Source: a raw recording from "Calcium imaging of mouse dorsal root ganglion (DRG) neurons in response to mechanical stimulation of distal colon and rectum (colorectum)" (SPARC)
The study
Mouse colorectum, spinal nerves and dorsal root ganglia (DRGs) are kept alive together ex vivo in 32–34°C Krebs solution. The collection was made to characterise how colorectal sensory neurons respond to mechanical stimuli (distension, mucosal shear) and then to chemical stimuli, and where those neurons lie in thoracolumbar and lumbosacral DRGs.

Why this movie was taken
It is one recording of many, not chosen for its content. It shows the L1 DRG of mouse 20200206 (female, 16.7 weeks, saline group). VGLUT2 sensory neurons express GCaMP6f (brighter when calcium rises); widefield. The stimulus, read from the file name, is mucosal shear: fluid flow along the colorectal lining (20–30 ml/min in the record). Onset times are not recorded. Only a small share of a ganglion's neurons serve the colon. Top panel: fluorescence as deposited, reduced in size. Bottom panel: same field, aligned, each spot's rise over its baseline relative to its surroundings (black none, white 4%), lightly smoothed; whole-field changes are hidden, and movement, focus shifts or debris can also light it up. Rings or crescents there during tissue shifts are probably dust. 175 frames, 0–34.8 s, about 0.2 s apart; one frame in 12 was kept, so brief events can be missed. Scale not recorded; the record's pixel size and frame rate do not fit this file.

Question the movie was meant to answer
Do any neurons in this ganglion change their calcium signal during mucosal shear, and if so which, when and for how long?

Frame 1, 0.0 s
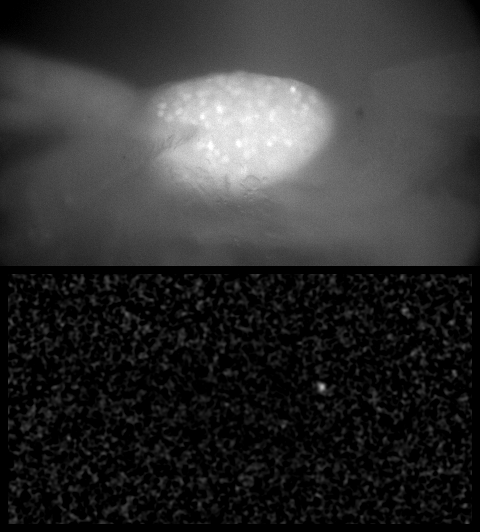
The L1 dorsal root ganglion holds the cell bodies of sensory neurons, each sending one axon branch to the body and another to the spinal cord; here the path to the colorectum is kept intact. In colonic afferents generally, fluid dragging on the mucosa can deform the endings and open mechanically gated channels. If this triggers spikes, they travel to the ganglion and can invade the soma, where voltage-gated channels admit calcium and GCaMP6f brightens within a fraction of a second, then fades more slowly. The experiment asks which somata, if any, do this during shear; most L1 neurons supply other targets and should stay quiet.

The ganglion now looks mostly at rest. Many VGLUT2 neurons stand out as bright round somata against a diffuse glow from out-of-focus cells, but that brightness mixes GCaMP6f expression, depth and resting calcium, so it does not identify active cells. Only one compact spot, near the ganglion's margin at the end away from the tissue fold, is clearly above its own baseline. It could be a neuron with spontaneous firing or calcium still falling from earlier activity, though movement or focus at the margin could mimic this. With shear onset unknown, it cannot yet be tied to the stimulus.

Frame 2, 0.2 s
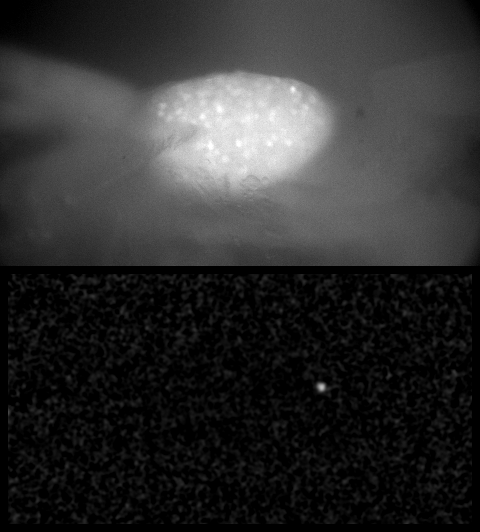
The neuron-sized spot near the ganglion's margin keeps its raised signal, and no other soma joins it. The spot stays in the same place and is at least as strong as before, while the speckle around it has dimmed, so random camera noise is now an unlikely cause. If it is a VGLUT2 neuron, its calcium is holding up over these 0.2 s. That fits either continued firing or the slow clearance of calcium after earlier spikes, since GCaMP6f in a large soma usually takes longer than this to fade. Two frames cannot separate these, and a small focus offset at the curved edge could also persist this long.

The other neurons stay at baseline: the fainter speckle elsewhere extends beyond the ganglion and so reflects noise rather than falling calcium. So far there is no sign of a group response to shear.

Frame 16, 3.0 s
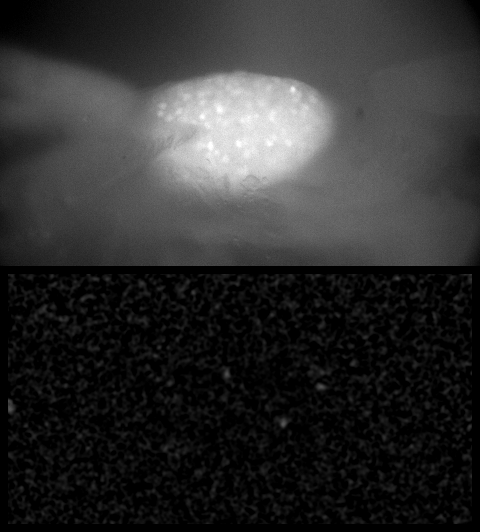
The neuron near the ganglion's margin probably goes on firing at a falling rate, and only then is its calcium simply cleared. Its signal holds near its maximum, 3-4% over baseline, to about 0.6 s, sinks by about a third by 1.6 s, pauses there to about 2.2 s, and then falls faster, to well under half by 3.0 s. Unaided clearance should be fastest at first; a pause followed by a steeper fall suggests further spikes until about 2 s, after which pumps and mitochondria take over. In lumbosacral ganglia recorded in this kind of preparation, GCaMP6f resolved single spikes at up to 4 Hz [PMC6513768], so one early burst would hardly keep a soma bright this long. A slow focus drift is less likely, because the change is confined to one soma-sized spot.

Two other neurons show weak rises. One, deep in the half of the ganglion away from the fold, brightens at roughly 1, 2 and 3 s; another, beside a bright soma nearer the fold, brightens at about 1.4-1.6 s and again from 2.6 s. Each returns to the same soma-sized place while the ganglion keeps its position, so low-rate spiking is likelier than movement, although the signals are small. A patch at the field edge, outside the ganglion, flickers too, but not in step with them. With no onset time, none of this can be tied to shear.

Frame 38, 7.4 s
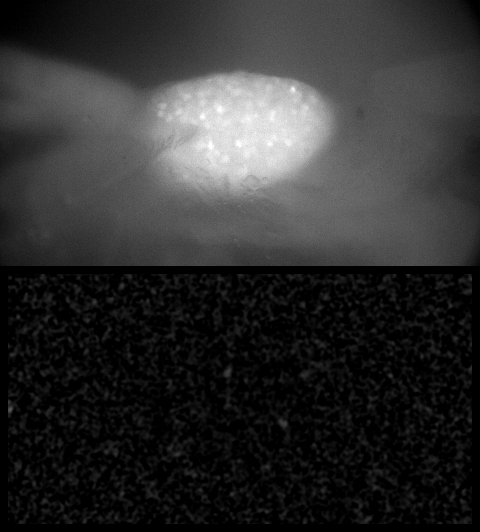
The marginal neuron clears the last of its calcium while two inner neurons probably go on spiking at low rate. The marginal signal is still just above the speckle at 3.8 s, reaches baseline only at about 5.4 s and does not rebound by 7.4 s. From about 2.2 s it falls with a time constant of roughly 1.5 s, as expected once a soma has stopped firing and pumps remove the calcium.

The neuron beside a bright soma nearer the fold rises about 1-2% again and again, around 3.2-4.2, 5.2-6.6 and 7.4 s, dipping between. The deeper neuron away from the fold falls quiet after 3.4 s, rises clearly at 5.4-5.6 s and is up again at 7.2-7.4 s. A third neuron, near the margin but about two to three soma widths from the first, is weakly raised at 3.6-4.2 and 7.0-7.4 s. Rises lasting half a second to about a second and a half at fixed places suit a few spikes at a time. Movement fits poorly, since the brightest somata, which a shift or focus change should affect most, stay steadier. The patch outside the ganglion flickers faster and independently.

Most other somata stay at resting calcium. The three cells keep different times, so no shared response to shear is evident.

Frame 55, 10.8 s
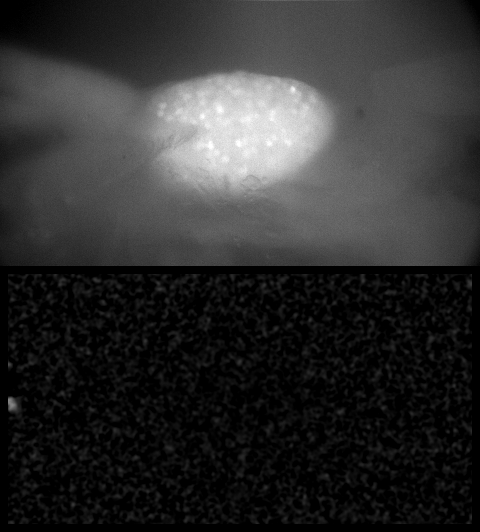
Several neurons probably make small, brief calcium rises, though most of the ganglion stays at rest. The inner neuron beside a bright soma rises about 1.5% around 9.2-9.8 s; the second neuron near the margin does so around 9.4-10.0 s; the deeper neuron away from the fold rises at 8.4-8.6, 9.4-9.6 and again at 10.2-10.4 s; and another inner neuron, nearer the ganglion's middle, appears at 10.0-10.2 s. Each occupies one soma-sized place and is near the speckle or gone by 10.8 s. A few spikes in each soma, followed by clearance within about a second, would give such rises.

Several of these overlap near 9.6 s, which could hint at a shared drive, but their starts and ends differ and over the recording so far they rise at different times, so chance overlap is as likely. They are also far briefer than the first marginal neuron's signal. A slight movement is a poor alternative, because the ganglion holds its position and its brightest somata do not flicker with them.

The patch at the field edge, strongest at 10.8 s, lies outside the ganglion and keeps no fixed timing with the neurons. It tells us little about them, or about when shear begins.

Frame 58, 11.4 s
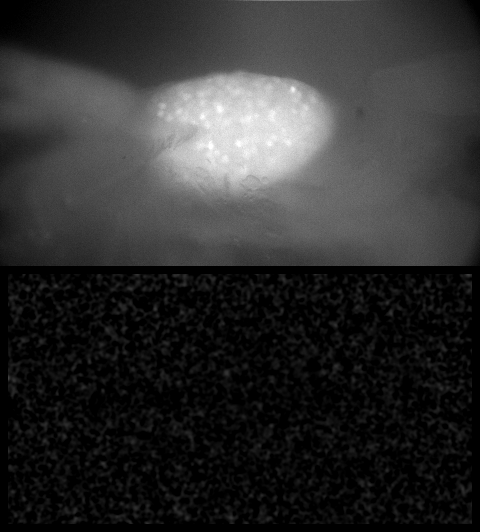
One inner neuron's calcium is settling while another's begins a weak rise. The deeper neuron away from the fold, raised at 10.4 s, fades through 10.8 s and is at baseline by 11.2 s, as expected when the calcium from a few spikes is cleared within about a second. The neuron beside a bright soma nearer the fold comes back faintly at 11.2-11.4 s, in the same place as its earlier rises. One rise this weak would not count alone, but its return to the same soma makes another few spikes plausible. The first marginal neuron stays at rest, and no soma makes a strong rise.

The patch outside the ganglion is present at 11.0 s and almost gone by 11.2 s. It does not sit on a ganglion cell, and it does not follow the neurons' timing, so it neither supports nor excludes movement of the ganglion, which holds its position. If shear is already under way, it produces no strong or shared calcium entry here; if not, this is ongoing background firing.

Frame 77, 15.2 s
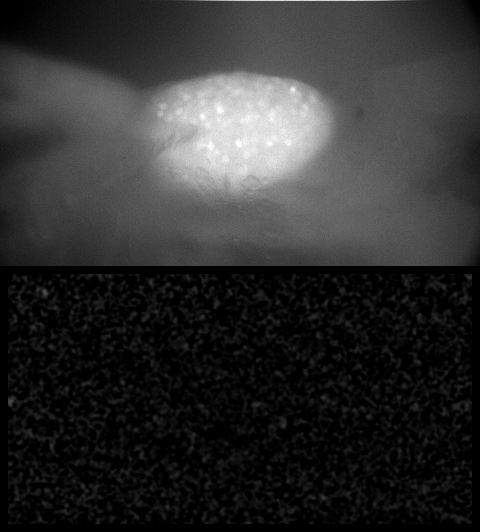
A second neuron near the ganglion's margin makes a clear, brief calcium rise. Its signal begins at about 12.8 s, peaks at 13.4-13.8 s at about 2% over baseline, and is lost by about 15 s. It lies two to three soma widths from the marginal neuron that was raised at the start, so it is a different cell; that first neuron stays at rest. A rise over half a second or so, then a fall over about a second, suits a short run of spikes admitting calcium that the soma then clears. The ganglion keeps its position, and the peak comes while the patch outside it is absent, so movement is a poor explanation.

The inner neurons also show weaker rises: the deeper one away from the fold at about 12.4 and 14.4 s, the one beside a bright soma around 14.0 s. Their timing differs from the near-marginal neuron's, so the cells look independently active.

The response ends within the interval, and most VGLUT2 neurons never leave resting calcium. Without a known onset, one cell's single rise cannot be told from spontaneous firing, though a brief response to shear would look much the same.

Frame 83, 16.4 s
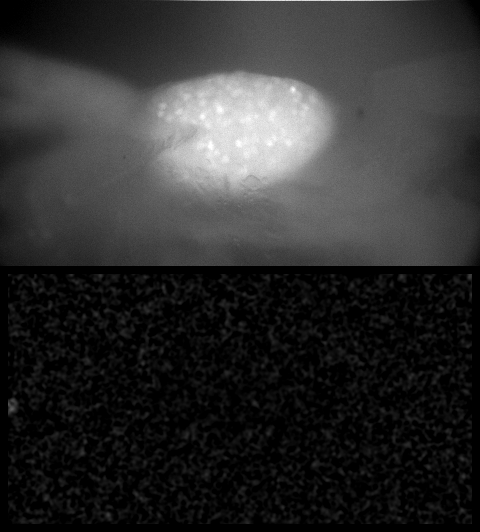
The deeper inner neuron, which had been brightening every second or so, falls quiet. Its last weak rise is at about 15.2 s, and by 16.0 s it sits at its lowest level so far. This suggests that its spikes have stopped for the moment and that its earlier level included calcium left by repeated firing. The neuron beside a bright soma nearer the fold hovers just above the speckle around 15.6-15.8 s and again at 16.4 s, too weakly to count as a separate event. Neither marginal neuron rises again.

Other VGLUT2 neurons stay at resting calcium. The patch at the field edge fades after 15.2 s and returns at 16.2-16.4 s, but it lies outside the ganglion and no soma changes with it. If shear is already flowing, it is not driving these cells, perhaps because few or none of them supply the stimulated mucosa; if not, this is a pause in background activity.

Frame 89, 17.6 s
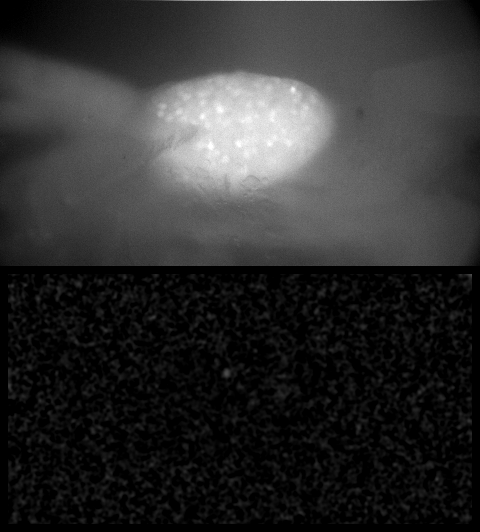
The inner neuron beside a bright soma, nearer the fold, probably fires again. Its spot rises from near the speckle at 17.0 s through 17.2 s to 17.6 s, about 1.5-2% over baseline, in the same place as its earlier rises. A few spikes adding calcium over half a second would give this. The signal is round and soma-sized, with no matching dark edge on the neighbouring bright soma, and the ganglion moves far too little to shift a bright cell's flank by this much, so a calcium rise is the better reading, although a local focus change cannot be fully excluded.

The patch outside the ganglion, strongest at 16.6-16.8 s, fades as the spot appears, but the two have shown no consistent relation before, so this looks like coincidence. The deeper inner neuron stays quiet, and so do most other somata. No group of neurons responds, so shear still has no identifiable effect here.

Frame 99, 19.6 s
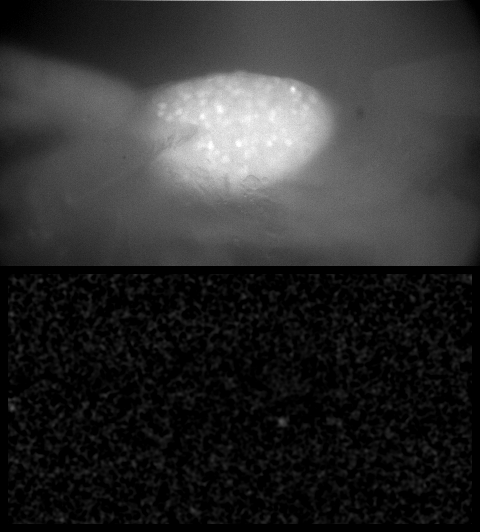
The inner neuron beside a bright soma completes a calcium transient, and the deeper inner neuron starts to fire again after a pause. The first signal peaks at about 17.8 s, falls through 18.2-18.8 s and is lost in the speckle by 19.0 s. A graded fall over about a second suits clearance of calcium from a few spikes.

The deeper neuron, in the half away from the fold, had been quiet since about 15.6 s. It emerges at 19.2 s and is clear at 19.6 s, in the place where it brightened repeatedly in the first 15 s, so this is probably one intermittently active cell rather than a newcomer. It is not centred on a prominent soma, and may be a dim VGLUT2 neuron or one lying below the focal plane. Its rise over about half a second fits spike-driven calcium entry. The patch outside the ganglion comes and goes during both events and matches neither.

The other neurons stay quiet. The two cells rise in turn rather than together, and with shear onset unknown neither event can be assigned to it.

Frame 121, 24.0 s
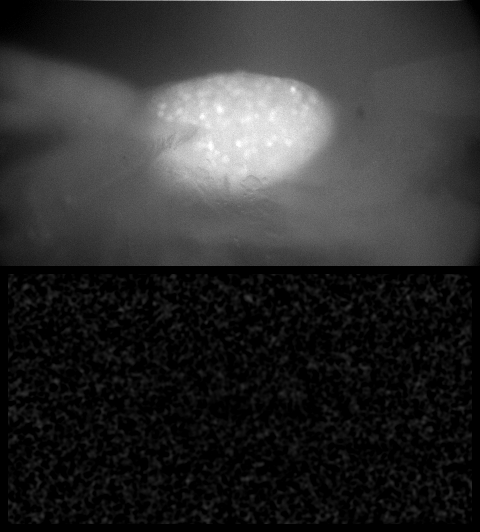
The deeper inner neuron holds raised calcium for over a second and then clears it. Its signal, about 2% over baseline, stays up from 19.6 to 20.4 s, begins to fall at 20.6 s, is weak at 20.8 s and gone by 21.0 s. With its start at 19.2 s, this makes about 1.6 s of raised calcium, longer than its earlier rises. That suits several spikes in succession, then clearance within about half a second. The patch outside the ganglion is weak or absent throughout and does not track it.

The neuron beside a bright soma makes one more weak rise at 20.2-20.6 s, then sinks by 22 s to its lowest level of the recording so far, as if its run of repeated firing has stopped. Two other rises are near the detection limit: the deeper neuron at 22.2-22.4 s, and the inner neuron nearer the ganglion's middle at about 22.6-22.8 s.

Most VGLUT2 neurons stay at resting calcium to 24.0 s. One cell pausing as another continues resembles independent background firing more than a group response, but without the onset time a brief shear response cannot be excluded.

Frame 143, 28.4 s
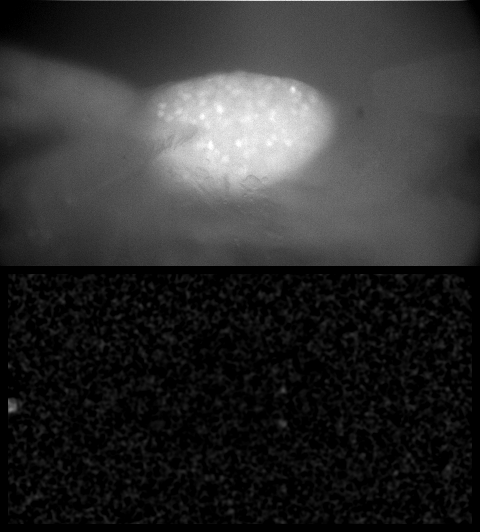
A previously quiet inner neuron fires, and the deeper inner neuron becomes active alongside it. The new cell, in the half of the ganglion away from the fold, is faint at 24.8 s, peaks at 25.4-25.8 s at about 2.5% over baseline, and has fallen to near the speckle by 26.4 s. A rise over half a second and a fall within a second suit a short burst of spikes. It then brightens twice more, weakly, at about 27.0 and 28.0-28.4 s.

The deeper neuron, about four soma widths away and the one that has flickered since the start, rises at 25.0-25.8 s, dips at 26.2 s, and then holds a stronger signal from 26.6 to 28.2 s, with peaks near 27.4 and 28.0 s. It is fading at 28.4 s. Repeated peaks on a raised level suit renewed spikes before the earlier calcium has cleared.

The two cells' rises overlap several times, although their largest peaks are about two seconds apart. A loosely shared drive is possible, but two cells overlapping over a few seconds could also be chance. Tissue movement would have to spare the brighter somata between and around them, which stay steady. Nearly all other neurons remain at rest, and with shear onset unknown neither cell can be called shear-responsive.

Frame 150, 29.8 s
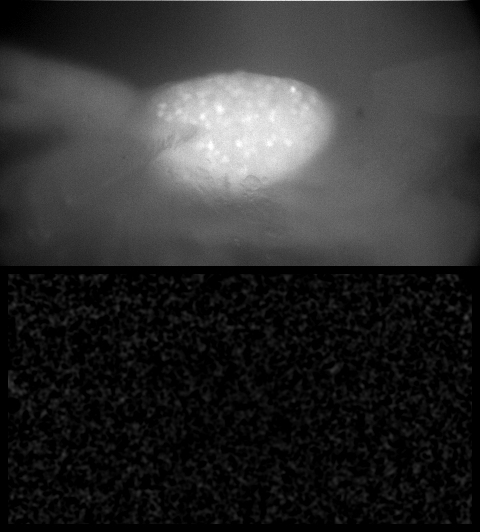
Both active inner neurons return to resting calcium. The deeper neuron away from the fold fades first, nearly gone at 28.6 s and in the speckle by 28.8 s, ending about two seconds of raised calcium that began near 26.6 s. The neuron four soma widths away, on a weak repeat of its earlier rise, is still visible at 28.6 s, faint at 28.8 s and lost by 29.0 s. Falls of this kind, half a second to a second long and in two somata, suit clearance once spiking stops.

The patch outside the ganglion is strongest at 28.6 s and gone by about 29.0 s, shortly after the neurons fade, and no soma lights up as it goes. A faint elongated streak at the ganglion's far margin at 29.8 s is not soma-shaped and is not a convincing transient. No renewed or shared activity appears by 29.8 s, so no shear response can be identified here.

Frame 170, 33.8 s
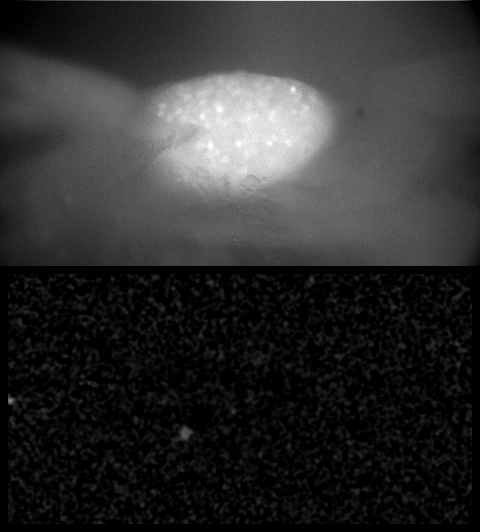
The deeper inner neuron, in the half of the ganglion away from the fold, makes its largest calcium rise so far. It climbs steadily from 30.4 s to a peak of about 3.5% over baseline at 31.2-31.4 s, then falls by more than half by 31.8 s and is at baseline by about 32.2 s. This is the same soma-sized place that brightened repeatedly before. A climb over a second that outlasts a single spike suits several spikes adding calcium faster than it is cleared, and the quick fall suits an abrupt stop. The patch outside the ganglion is absent at the peak.

A second signal begins on the fold side of the ganglion at about 33.0 s and grows through 33.8 s. An out-of-focus neuron taking in calcium could look like this. However, it is irregular, starts with a partly ring-like outline, is about one and a half soma widths across, and lies beside wrinkled surface tissue over no prominent soma, so local slipping of that tissue is at least as likely.

The two signals do not overlap and most other neurons stay at rest, so no shared shear response is evident.

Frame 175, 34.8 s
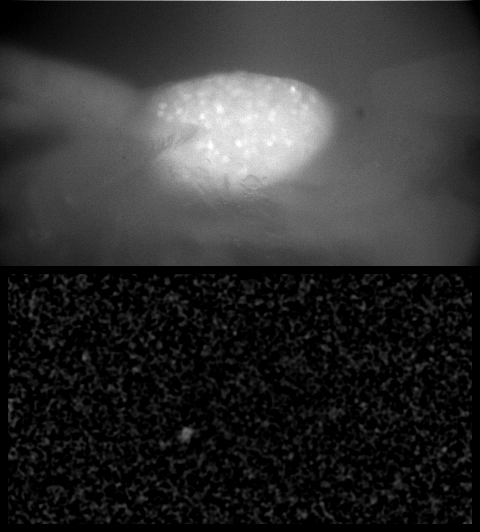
A signal on the fold side keeps building as the recording ends, and could be either a deep VGLUT2 neuron holding raised calcium or slipping surface tissue. It climbs over about a second to roughly 2% over baseline at 34.0 s and then holds, or rises slightly, to 34.8 s in the same place. Continued firing in a dim or deep soma, whose scattered light looks broad, would give this. However, the patch is wider than the soma-sized events seen elsewhere, began with a partly ring-like outline, and has a fainter, diffuse companion beside the fold at 34.2-34.6 s, which favour local tissue movement at least as much. The movie ends before any decay could settle this.

The deeper inner neuron away from the fold shows one more weak, brief rise at 34.0-34.2 s; most other somata stay at rest. Across the recording, a few neurons made small rises, mostly half a second to two seconds long. Two inner cells did so repeatedly from the first seconds, which looks more like ongoing firing than a response to one stimulus. None can be assigned to shear.

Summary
The L1 ganglion holds sensory neuron somata whose endings lie in the colorectum and other targets. In lumbosacral ganglia recorded in this kind of preparation, single spikes invading the soma brighten GCaMP6f [PMC6513768]. Here most VGLUT2 neurons stayed at resting calcium for all 34.8 s, but about six soma-sized sites did not. A neuron near the margin away from the fold was already raised by 3-4% at 0.0 s, paused in its decline at about 1.6-2.2 s and reached baseline at about 5.4 s, as if it fired at a slowing rate and then cleared its calcium. A deeper inner neuron rose again and again from the first seconds to 15 s, paused, and fired more strongly at 19.2-20.8, 25.0-28.4 and 30.4-32.0 s. Another, beside a bright soma, rose repeatedly to about 20.6 s and then stayed quiet. A second near-marginal neuron peaked at 13.6 s after weaker rises, a further inner neuron at 25.6 s, and another near the middle, weakly, at about 10 s. The ganglion itself hardly moved. A broad signal beside the wrinkled surface on the fold side, from 33.0 s to the end, could be a deep neuron or slipping tissue.

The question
The movie answers partly. A few neurons probably changed calcium, but none can be called shear-responsive. The clearest are the marginal neuron (0.0 to about 5 s, start unseen), the near-marginal neuron (12.8-14.8 s), the quiet inner neuron (24.8-26.4 s, with weaker repeats to 28.8 s) and the deeper inner neuron (repeatedly, most strongly at 30.4-32.0 s). Rises are 1-4% and mostly last half a second to two seconds. Some overlap, around 9.6 s and 25-28 s, but no frame shows many neurons rising together and staying raised. Colonic mucosal afferents are generally silent at rest and answer light stroking with a brief burst [PMC6288476]. The two repeatedly active cells do not fit that pattern well; the single bursts fit it better. Because shear onset is unknown and few L1 neurons serve the colon, an evoked burst cannot be told from spontaneous firing, and brief or weak responses could be missed.

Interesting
1. The deeper inner neuron may be one spontaneously active afferent: its rises fall on the same spot throughout, about a second or two apart at first, then in fewer, larger groups. Confidence is moderate that it is one cell and low that the firing is spontaneous. Full-rate traces before and during shear, with the peripheral nerve blocked by lidocaine, would test this.

2. The marginal neuron may be mechanosensitive. In two other recordings of this ganglion, made during probable distension, the same site rises after several quiet seconds; in another shear recording, perhaps at a different focal depth, it stays quiet. Afferents that respond to both stretch and mucosal stroking are reported to be absent from the mouse splanchnic pathway [PMC6288476], so a muscular afferent with leftover or spontaneous activity is one guess. Confidence is low without stimulus times. Repeating timed distension and shear at one focal depth would settle it.

3. Most active cells are not among the most prominent somata. They may have low resting GCaMP6f signal or lie deeper. Confidence is low, since measuring rise over baseline can favour dim cells. Two-photon imaging with a calcium-independent marker would separate depth and expression from activity.

